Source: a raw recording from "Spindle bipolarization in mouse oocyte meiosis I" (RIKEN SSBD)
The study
The authors examine how the spindle becomes bipolar in mouse oocytes, which lack centrosomes, and test what kinetochores contribute in meiosis. They compare oocytes with and without Ndc80, a kinetochore protein; Zp3-Cre is used to delete the floxed gene in the oocyte.

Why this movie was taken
It is a control, an Ndc80f/f oocyte with no Zp3-Cre named, for comparison with Ndc80-deleted oocytes. It is one recording of a raw collection and was not chosen for what it shows. Left panel: EGFP-Map4 (microtubules, green) and H2B-mCherry (chromosomes, magenta), a maximum projection of 11 confocal planes 4 µm apart, so depth is lost. Right panel: transmitted light, middle plane only. Each panel is 53 µm wide (0.119 µm per pixel). There are 148 frames about 5.03 min apart, from 0 to 738.9 min; the stage at the first frame is not recorded. 35 frames are missing and black. Jumps of the whole field are probably the microscope re-centring on the chromosomes. Images are smoothed (gamma 0.8), with one fixed contrast per channel; bleaching is uncorrected, and a weak channel may show mostly background.

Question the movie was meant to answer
How do the microtubules and chromosomes change in shape and arrangement over time in an oocyte with Ndc80 intact?

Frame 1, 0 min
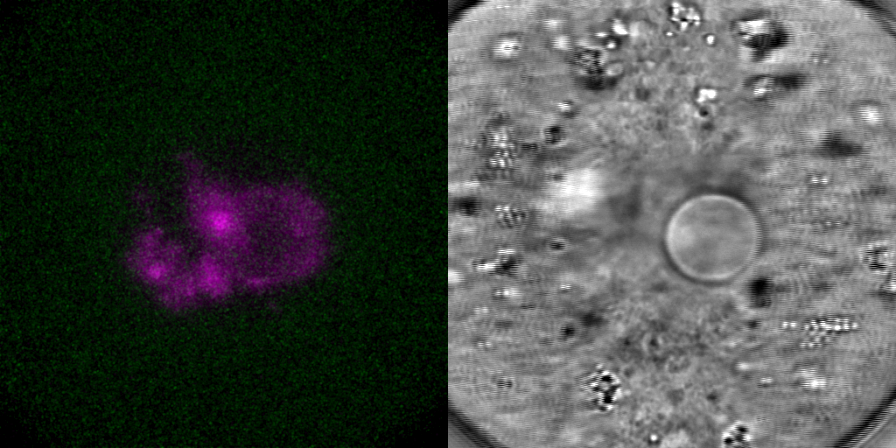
A fully grown mouse oocyte holds its chromosomes in a large nucleus, the germinal vesicle, arrested in prophase of meiosis I. When Cdk1 is activated, the nuclear envelope breaks down, the nucleolus disperses and the chromatin condenses into 20 bivalents. With no centrioles to define two poles, microtubules grow from many acentriolar organizing centres and around chromatin, and motors and crosslinkers sort them into a bipolar spindle. Ndc80 couples kinetochores to microtubule ends. This oocyte should retain it, so it shows how microtubules and chromosomes become organized when kinetochores are intact, as the reference for Ndc80-deleted oocytes.

The oocyte is still in prophase, at the germinal vesicle stage. EGFP-Map4 is weak and nearly even in the cytoplasm but clearly weaker in a round zone about 21–23 µm across that coincides with the chromatin. The nucleus therefore probably still excludes this protein, which means its envelope is intact. A smooth, round nucleolus about 11 µm across persists in transmitted light, and H2B-mCherry forms a matching rim around it. The rest of the chromatin spreads diffusely over about 24 µm, with a few brighter foci, probably chromocentres, and no separate bivalents. No asters or spindle are visible, although sparse cytoplasmic microtubules could go undetected.

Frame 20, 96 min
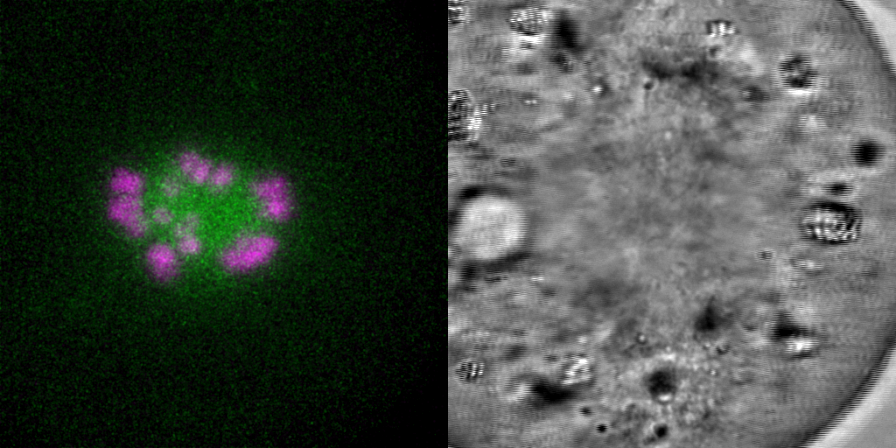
The oocyte has left prophase and entered prometaphase I, and its microtubules now form an apolar mass with the chromosomes arranged around it. While the nucleolus was still intact, EGFP-Map4 gathered into a focus at the nucleus, clear by 15 min and larger at 20 and 30 min, probably as an organizing centre at the nuclear surface became active. The nuclear zone that excluded EGFP-Map4 was still partly visible at 30 min. By 40 min microtubule signal filled it, the nucleolus had gone and H2B-mCherry had condensed into a compact cluster, so germinal vesicle breakdown most likely fell between 30 and 40 min. The pale sphere left afterwards coexisted with the nucleolus and has no H2B rim, so it is probably a vacuole.

Microtubules first massed beside the clustered chromosomes, which then spread apart into a ring about 22 by 16 µm with microtubules inside. In other mouse oocytes, growing microtubules and chromokinesins drive chromosomes to the surface of a microtubule ball, which could explain this outward move. Weaker H2B spots inside the ring may be chromosomes above or below it. I see no poles or spindle axis yet.

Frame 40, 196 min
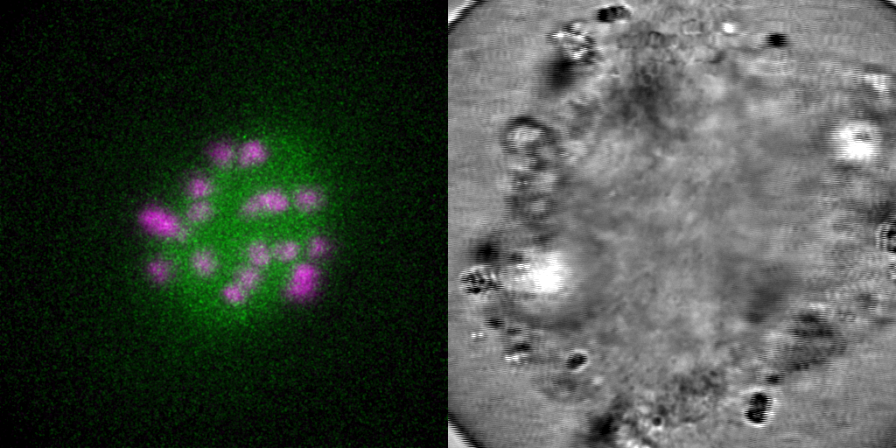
The oocyte remains in prometaphase I, but its bivalents have separated from one another and its microtubule ball has grown past them. Between 96 and 131 min the clumped ring resolved into discrete H2B-mCherry bodies and rounded up to about 21 by 19 µm. The chromosome array then stayed about that size, with roughly 15 to 19 bodies countable in different frames, so some of the expected 20 bivalents probably overlap.

EGFP-Map4 was mostly enclosed by chromosomes until about 161 min. By 181 min it bulged beyond them on one side, and by 196 min on two roughly opposite sides, so microtubules may be starting to sort along an axis. In other mouse oocytes, Kif11 and antiparallel crosslinkers drive this step. No focused poles are visible, so I would not call it bipolar yet.

Many bodies now project inside the outline. They may lie on the ball's upper or lower surface, or have moved inward; the projection cannot separate these.

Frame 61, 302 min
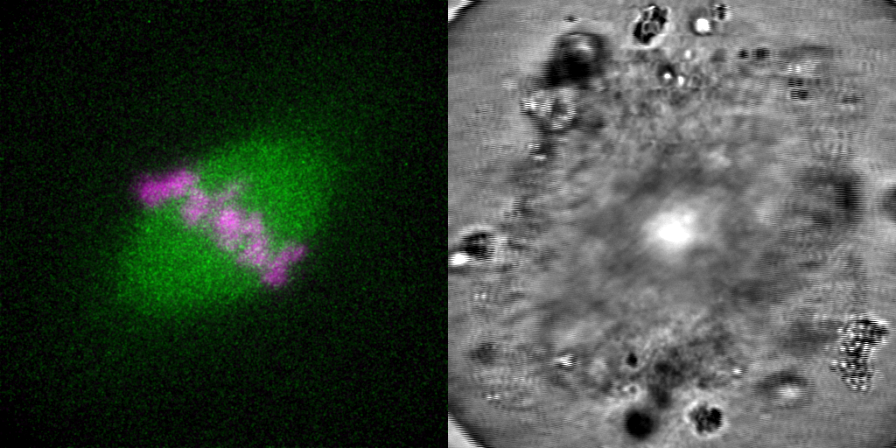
The oocyte has built a bipolar spindle and gathered its bivalents at the equator, so it is in late prometaphase or metaphase I. The microtubule mass did not lengthen steadily: having been about a third longer than wide at 196 min, it was nearly round again at 231–251 min, either because an early axis relaxed or because it tilted in depth. The chromosomes nevertheless formed a loose belt from 231 min with EGFP-Map4 on both sides, across the earlier axis. The mass was still only slightly elongated at 266 min, but by 281 min it was a barrel about 30 µm long. Antiparallel sliding by Kif11, which elongates a spherical spindle in mouse oocytes [PMC12457643], could drive this, although a tilted spindle turning into view could exaggerate it: the open chromosome ring at 266 min may be the belt seen obliquely.

At 281 min several bivalents were stretched along the spindle axis, as expected if homologous kinetochores are pulled toward opposite poles. By 302 min the bivalents had drawn into a plate about 20 µm wide, still uneven and extending beyond the microtubules at its edges. Here bipolarity preceded tight alignment. The ends remain broad, and Ndc80's own contribution requires the deleted oocytes.

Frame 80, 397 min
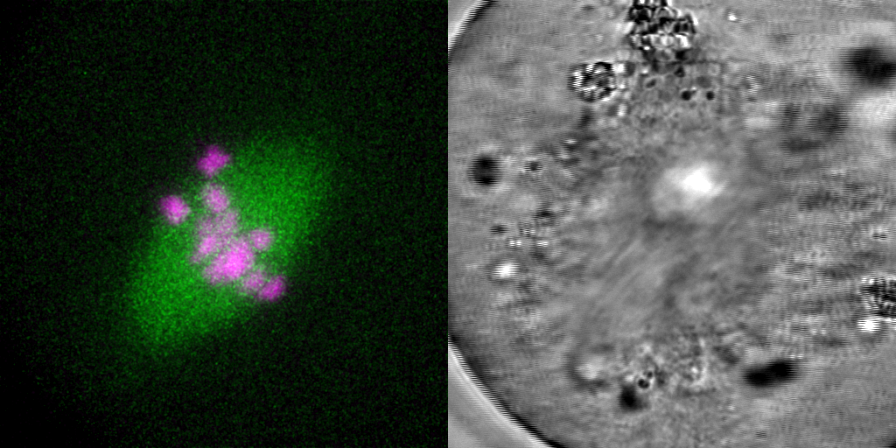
The oocyte is holding a bipolar spindle without finishing chromosome alignment, so it still belongs in late prometaphase I. EGFP-Map4 has gone from a broad barrel to a slightly slimmer, more tapered spindle with little change in its length of 30–33 µm, which probably reflects continued bundling and focusing rather than further elongation. The long axis is not fixed: in projection it swung about 10 degrees one way by 317–332 min and then about 20 degrees back by 397 min.

The bivalents have not settled into a tighter plate. They were stretched along the axis at 332 min and fairly compact at 352 min. One round H2B-mCherry body stood apart at the edge of one flank from about 322 min, and by 382 min two lay outside the microtubules there. One now sits about 6 µm off the equator. These may lack stable bipolar attachments, although single kinetochore fibres could be too faint to see. Intact Ndc80 therefore does not mean prompt alignment here. No homologs have separated, which fits an active spindle checkpoint.

The oocyte edge near one pole has come closer to the chromosomes, possibly the start of migration toward the cortex, which is actin-dependent in other mouse oocytes.

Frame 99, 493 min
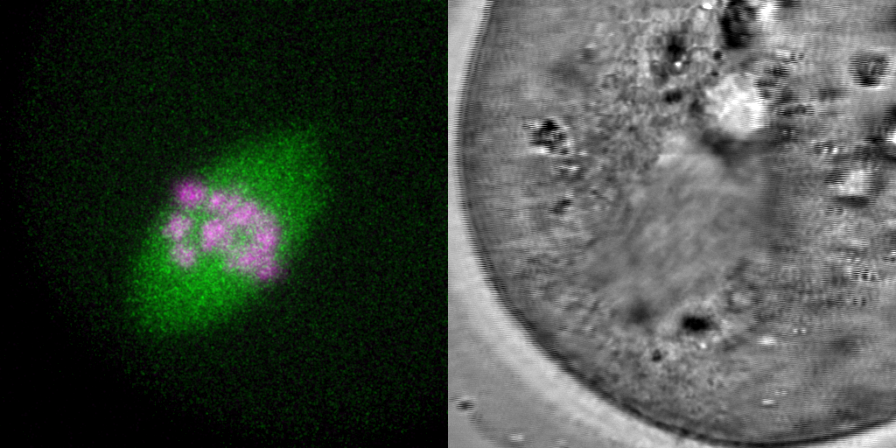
The oocyte has moved its meiosis I spindle toward the cortex, one pole first, while the bivalents remain together. Along the spindle axis, the distance from chromosomes to the oocyte edge falls from roughly 28 µm at 397 min to 23 µm at 422 min and 20–21 µm by 452 min, then holds to 493 min. The spindle therefore appears to have arrived and paused. The vacuole-like sphere meanwhile falls behind on the opposite side, an independent sign that the spindle travelled. This strengthens the earlier suspicion of migration. In other mouse oocytes actin drives it, positioning division for a small polar body.

EGFP-Map4 keeps its tapered bipolar form. The two outlying bivalents came back against the chromosome group by 412 min, but bodies stayed at that flank, two of them shifting toward the cortical pole from about 447 min, so alignment was not fully corrected. The array has since opened into a ring. Its spindle also looks shorter, about 31 µm against 34 µm at 422–462 min, so a belt seen obliquely as the spindle tilts is more likely than renewed scatter alone. There is no anaphase: no two homolog sets have parted.

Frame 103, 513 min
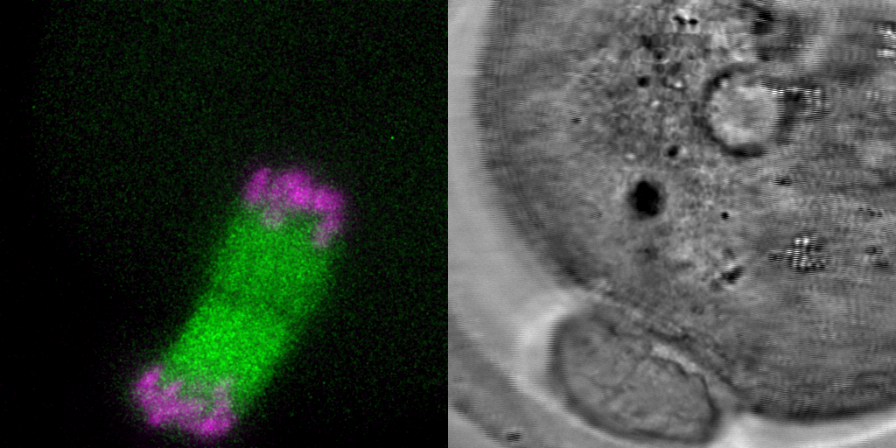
The oocyte has completed homolog separation and is casting one set into the first polar body. At 503 min the H2B-mCherry array was a single disc; by 508 min it had split into two sets about 18 µm apart, with no laggard between them. This implies that APC/C-driven separase had cut arm cohesin, with the checkpoint presumably satisfied. The sets are now about 28 µm apart and compacted into curved plates, so spindle elongation (anaphase B) probably adds to poleward pulling. If the labels are right, this is very fast; tilt may also have shortened the 508 min distance.

Both sets looked like open rings at 508 min but are edge-on now, favouring tilt for the 493 min ring.

EGFP-Map4 is brighter in a dense central spindle, split by a dim midline where antiparallel overlap proteins such as PRC1 probably sit. A polar body about 20 by 12 µm holds the cortical set. The central spindle remains about 11 µm wide, so cytokinesis is probably unfinished despite a near-complete boundary in the single transmitted plane.

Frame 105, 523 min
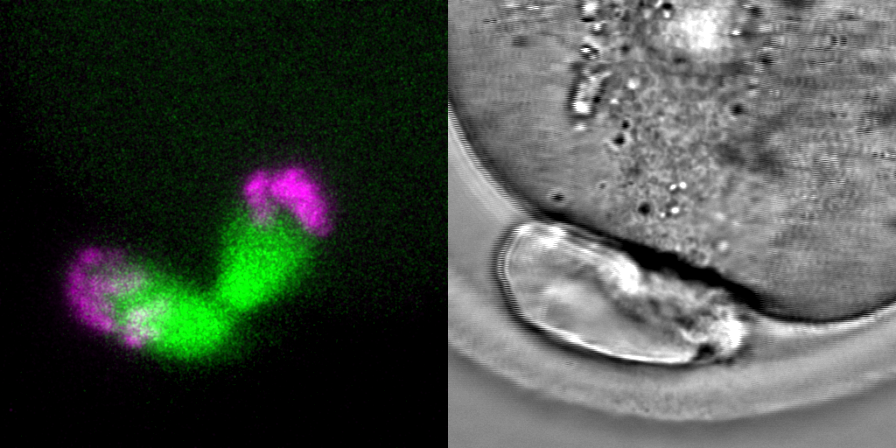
The oocyte is now in telophase I, with the cytokinetic ring closing on the central spindle as the polar body swings sideways. Where EGFP-Map4 crosses between the two cells, the bundle narrows from about 11 µm to roughly 6 µm by 518 min and 4–5 µm now. The narrowing is centred on the dim midline, as expected if RhoA-driven actomyosin contracts at the antiparallel overlap. EGFP-Map4 brightens beside this waist, probably because microtubules are squeezed together. A bridge remains, so abscission has not been shown.

The spindle bends by about 50–55 degrees, almost all by 518 min, while further constriction follows. Its halves keep a combined length of 27–28 µm, so the shorter straight distance between chromosome sets reflects bending rather than their return. The polar body also lengthens and lies against the oocyte beneath the zona pellucida, which probably deflects it.

The retained H2B-mCherry set is becoming denser and less resolved. The polar-body set looks fainter and broader, possibly from tilt or depth, so unequal compaction is uncertain.

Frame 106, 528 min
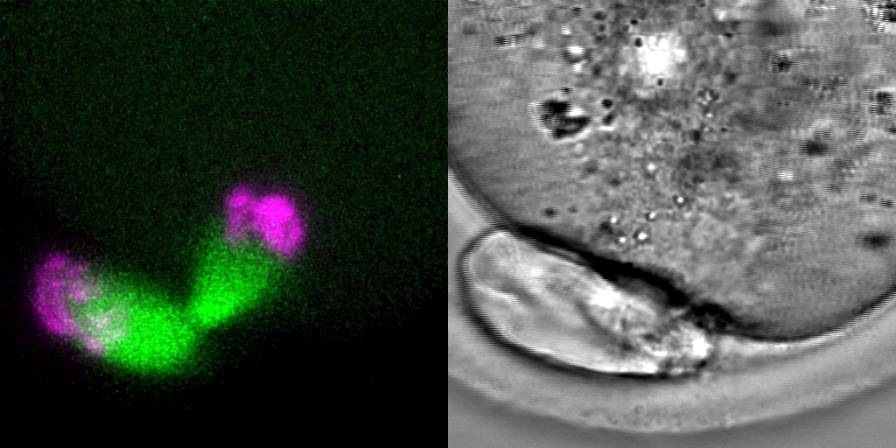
The oocyte stays in late telophase I, with the two cells still linked by a microtubule bridge. Cleavage has slowed: where EGFP-Map4 crosses between them, the waist is now about 4 µm, barely narrower than before. The closing ring is probably meeting resistance from the tightly bundled midzone, which would be maturing into a midbody. Continuous signal up to the waist gives no evidence of abscission.

The bent spindle keeps its geometry. Each half is still about 14 µm long, the chromosome sets remain roughly 25 µm apart, and polar body and spindle shift together, mostly from field re-centring. The bend therefore appears to have settled once the polar body lay against the oocyte.

On the oocyte side, EGFP-Map4 looks weaker beside the chromosomes than near the waist, possibly early loss of spindle microtubules while the midzone persists. The retained H2B-mCherry set is slightly more compact and lobed, without visible decondensation. The polar-body set remains broader and fainter, leaving tilt or depth as possible explanations.

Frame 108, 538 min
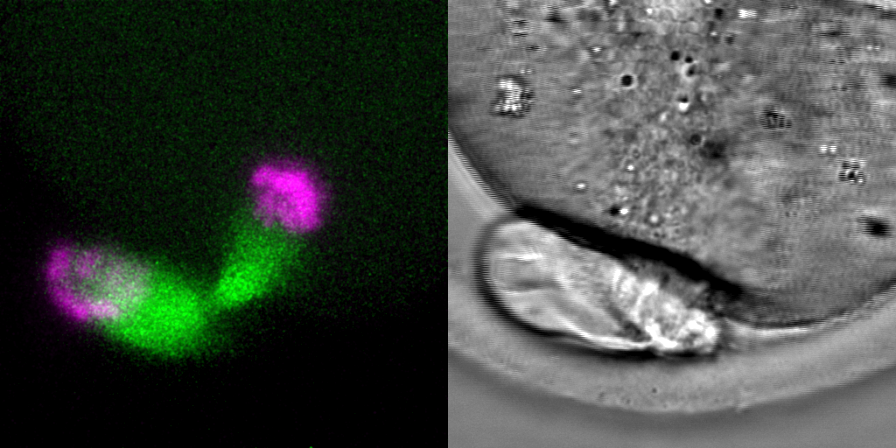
The oocyte is still in late telophase I, and the half-spindle it keeps is thinning while its chromosomes gather into one mass. On this side EGFP-Map4 is narrower and dimmer than at 528 min, especially next to the chromosomes, and is strongest toward the waist. This supports the earlier suspicion that spindle microtubules are being lost there before the midzone, although a shift in depth could also dim them. The retained H2B-mCherry set has lost its lobes and forms a dense body about 9–11 µm across, with no sign of decondensation. Such clustering would help keep the set together for meiosis II.

The waist has closed slightly, to about 3–4 µm, and dimmed, and the sets stay about 26 µm apart, so the bridge geometry is essentially stable and abscission is still unshown. In the polar body, EGFP-Map4 now overlaps more of the fainter H2B set. Microtubules may be spreading over these chromosomes, but a tilted half-spindle would look the same in projection.

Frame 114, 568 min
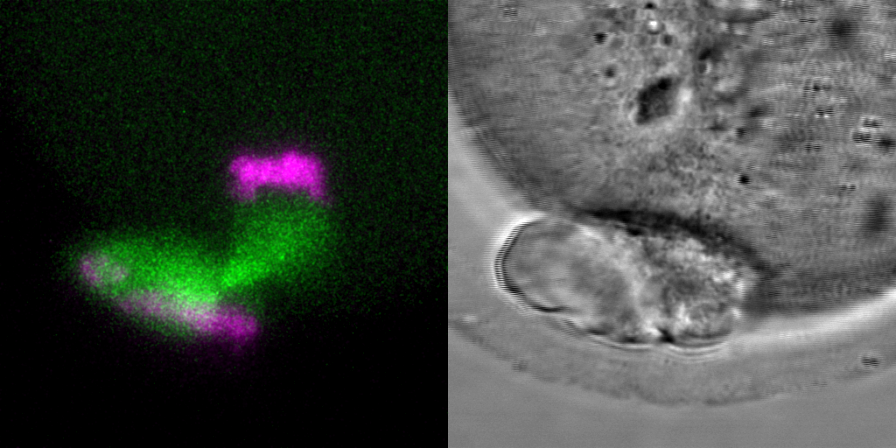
The oocyte is leaving telophase I for the transition to meiosis II, and its retained half-spindle is being rebuilt rather than dismantled. From about 548 min EGFP-Map4 fans out beneath the chromosomes, reaching roughly 12 µm wide, while the bright stem beside the bridge shortens and dims by 568 min. Microtubules are probably regrowing near chromatin as midzone bundles loosen, with rising cyclin B–Cdk1 a likely driver. The thinning at 538 min was therefore not the start of lasting disassembly.

The retained H2B-mCherry mass now appears as a plate about 11 by 5 µm, still condensed, as expected without an interphase. It may have flattened or turned edge-on, so the earlier gathering into one mass is uncertain. Microtubules lie only on its bridge side, so no bipolar meiosis II spindle exists yet.

In the polar body, H2B spreads from the far end along one flank to near the bridge, about 21 µm, too long for tilt alone; chromosomes are probably dispersing among its microtubules. Abscission remains unshown.

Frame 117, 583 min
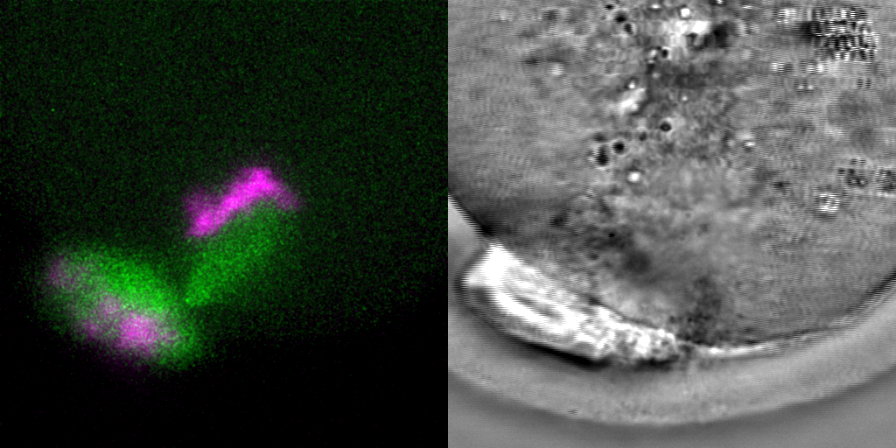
The oocyte is reorganizing the half-spindle it kept, and its chromosomes and microtubules no longer share the anaphase axis. The still-condensed H2B-mCherry plate swings by roughly 30 degrees, all of it by 578 min, while the polar body turns slightly the opposite way, so this is not rotation of the whole pair. One end approaches the bridge (about 12 to 9 µm), so the plate now lies along the flank of the EGFP-Map4 mass rather than across its far end. This is probably the start of meiosis II spindle assembly, as old bundles loosen and new microtubules reorganize around chromatin. A rotation in depth could contribute. Microtubules remain on one side of the plate, without a second pole.

EGFP-Map4's bright stem at the bridge has faded into a blunt tip, suggesting further midzone loss, but abscission is still unproven.

In the polar body, H2B draws back from beside the bridge into patches among the microtubules, spanning about 17 µm rather than 22, so its earlier dispersal was not progressive. The polar body's apparent flattening follows alternating focal planes.

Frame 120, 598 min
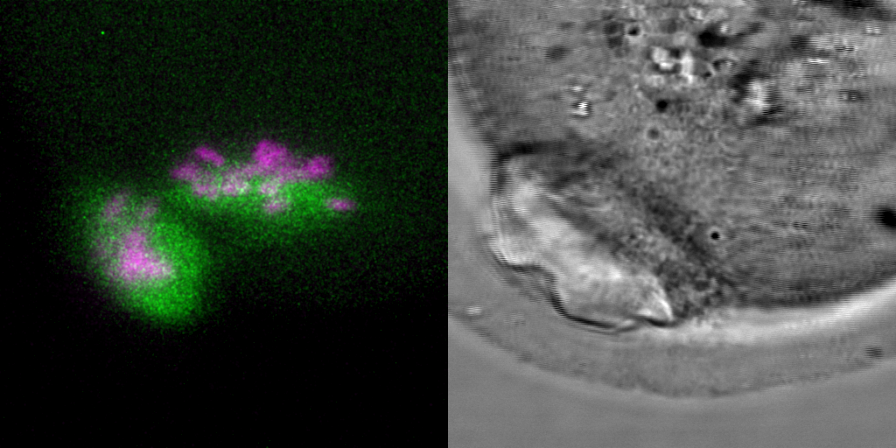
The oocyte has entered prometaphase II: its retained chromosomes are coming apart from one another while the old half-spindle turns into a new microtubule array. The H2B-mCherry plate becomes knobbly at 588 min and by 598 min resolves into about a dozen bodies over roughly 19–21 µm, against 14 µm before, with one near the far end of the array. These are probably dyads (paired sister chromatids), some of the expected 20 overlapping. They stay condensed, so this is dispersal rather than decondensation.

EGFP-Map4 loses its tip toward the bridge by 593 min and then lies as a band along the chromosomes, overlapping many of them. The oocyte's microtubules have therefore largely left the midzone, though abscission remains unproven. Microtubule growth and motor sorting probably spread the dyads, much as in meiosis I. No two poles are clear yet.

The chromosome array turns back by about 25 degrees, nearly undoing the earlier swing of the plate. The polar-body chromosomes turn about 30 degrees in the same sense, so whole-cell rotation probably accounts for much of it. Polar-body H2B gathers to roughly 12 µm, without a visible spindle.

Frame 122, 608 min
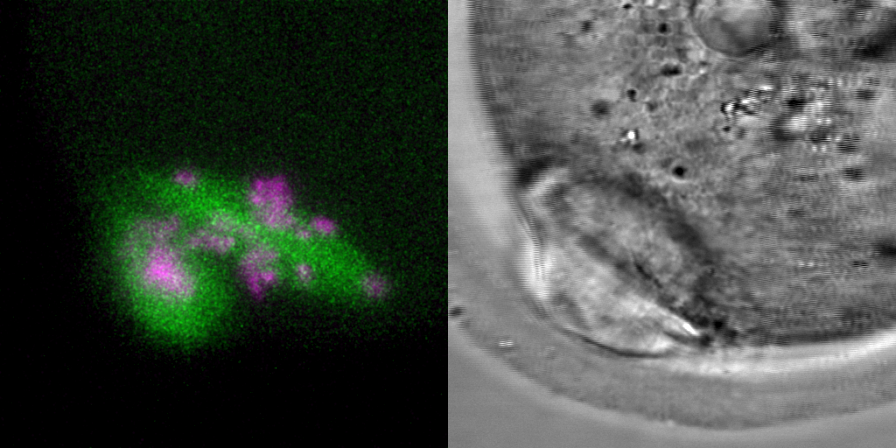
The oocyte is stretching its prometaphase II array into an elongated, probably bipolar spindle, with its dyads now around the microtubules instead of mostly along one flank. The oocyte's EGFP-Map4 band lengthens from about 20 to roughly 30 µm in 10 min and extends past the chromosomes' middle in both directions. As in meiosis I, Kif11 sliding of antiparallel microtubules could drive this, though rotation in depth could reveal length and both flanks. The end beside the polar body overlaps it in projection, and neither end is focused, so two poles remain unproven.

H2B-mCherry bodies reach the opposite flank by 603 min. By 608 min two clusters face each other across the mid-region, spanning about 13 µm, perhaps an early, loose belt. Several dyads remain outside it, including the one near the far end, so alignment is incomplete.

Polar-body H2B keeps one main mass without a recognizable spindle, so only the oocyte's set shows this organization.

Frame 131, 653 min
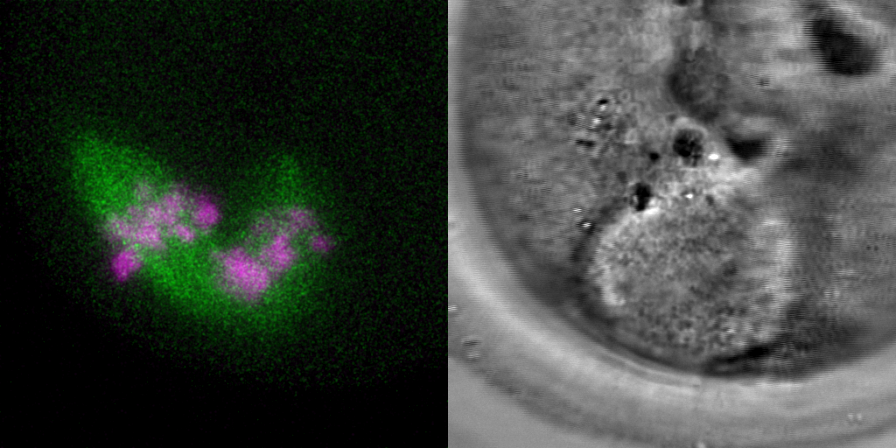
The oocyte is gathering its dyads toward the equator of a more clearly bipolar prometaphase II spindle. By 653 min its H2B-mCherry bodies form a belt about 12–13 µm wide, roughly perpendicular to an EGFP-Map4 array about 23 µm long. The inner end tapers, but the other overlaps the polar body, so its pole is still unclear. One dyad sat at the inner tip at 633 and 643 min, about 13 µm from the belt. At 648 min a single body lies within the inner half-spindle, about 8 µm from the belt, and by 653 min it is no longer separate. It therefore seems to have congressed along the spindle at about 1 µm per minute, probably through kinetochore attachment. At least one body still lies at the belt's edge.

The polar body changes from a flattened profile to a disc about 22 µm across, so the oocyte has probably rolled, briefly superimposing both sets. The set over that disc is probably the polar body's. Its clumped chromosomes now have EGFP-Map4 on two sides, weakening my earlier view that only the oocyte's set was organized.

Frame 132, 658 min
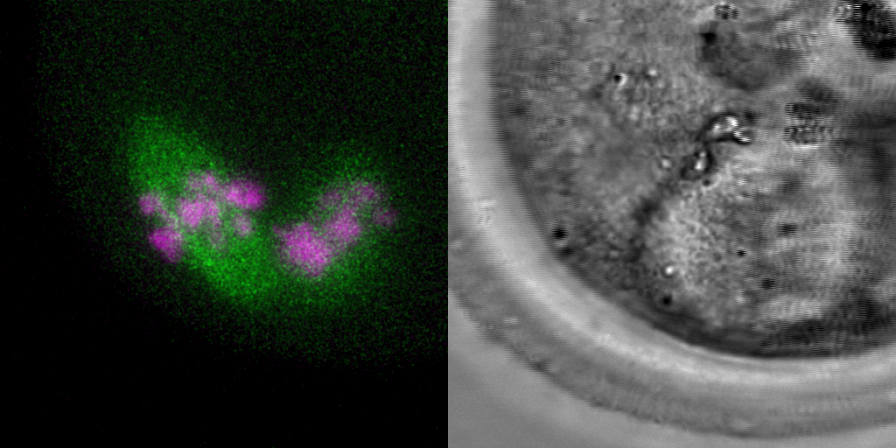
The oocyte holds a bipolar prometaphase II spindle whose dyads are still not tightly aligned. Its EGFP-Map4 array is about 25 µm long, close to its length at 653 min, but the outer half now shows more clearly beside the polar-body chromosomes. With microtubules extending about 12–13 µm on each side of the belt, two opposed half-spindles look more convincing than before. The outer end is blunter than the inner one, so a focused pole there is still not shown.

The H2B-mCherry belt remains about 13 µm wide, and its dyads are easier to tell apart. Several sit off the midline or at the flanks, so kinetochore attachments are probably still being adjusted, and there is no sister separation.

The two chromosome sets lie about 2 µm farther apart in projection, and the polar-body outline is less distinct. Continued rolling with a changed focal plane explains this better than active movement. The polar-body chromosomes stay clumped in weak EGFP-Map4, without a clear spindle.

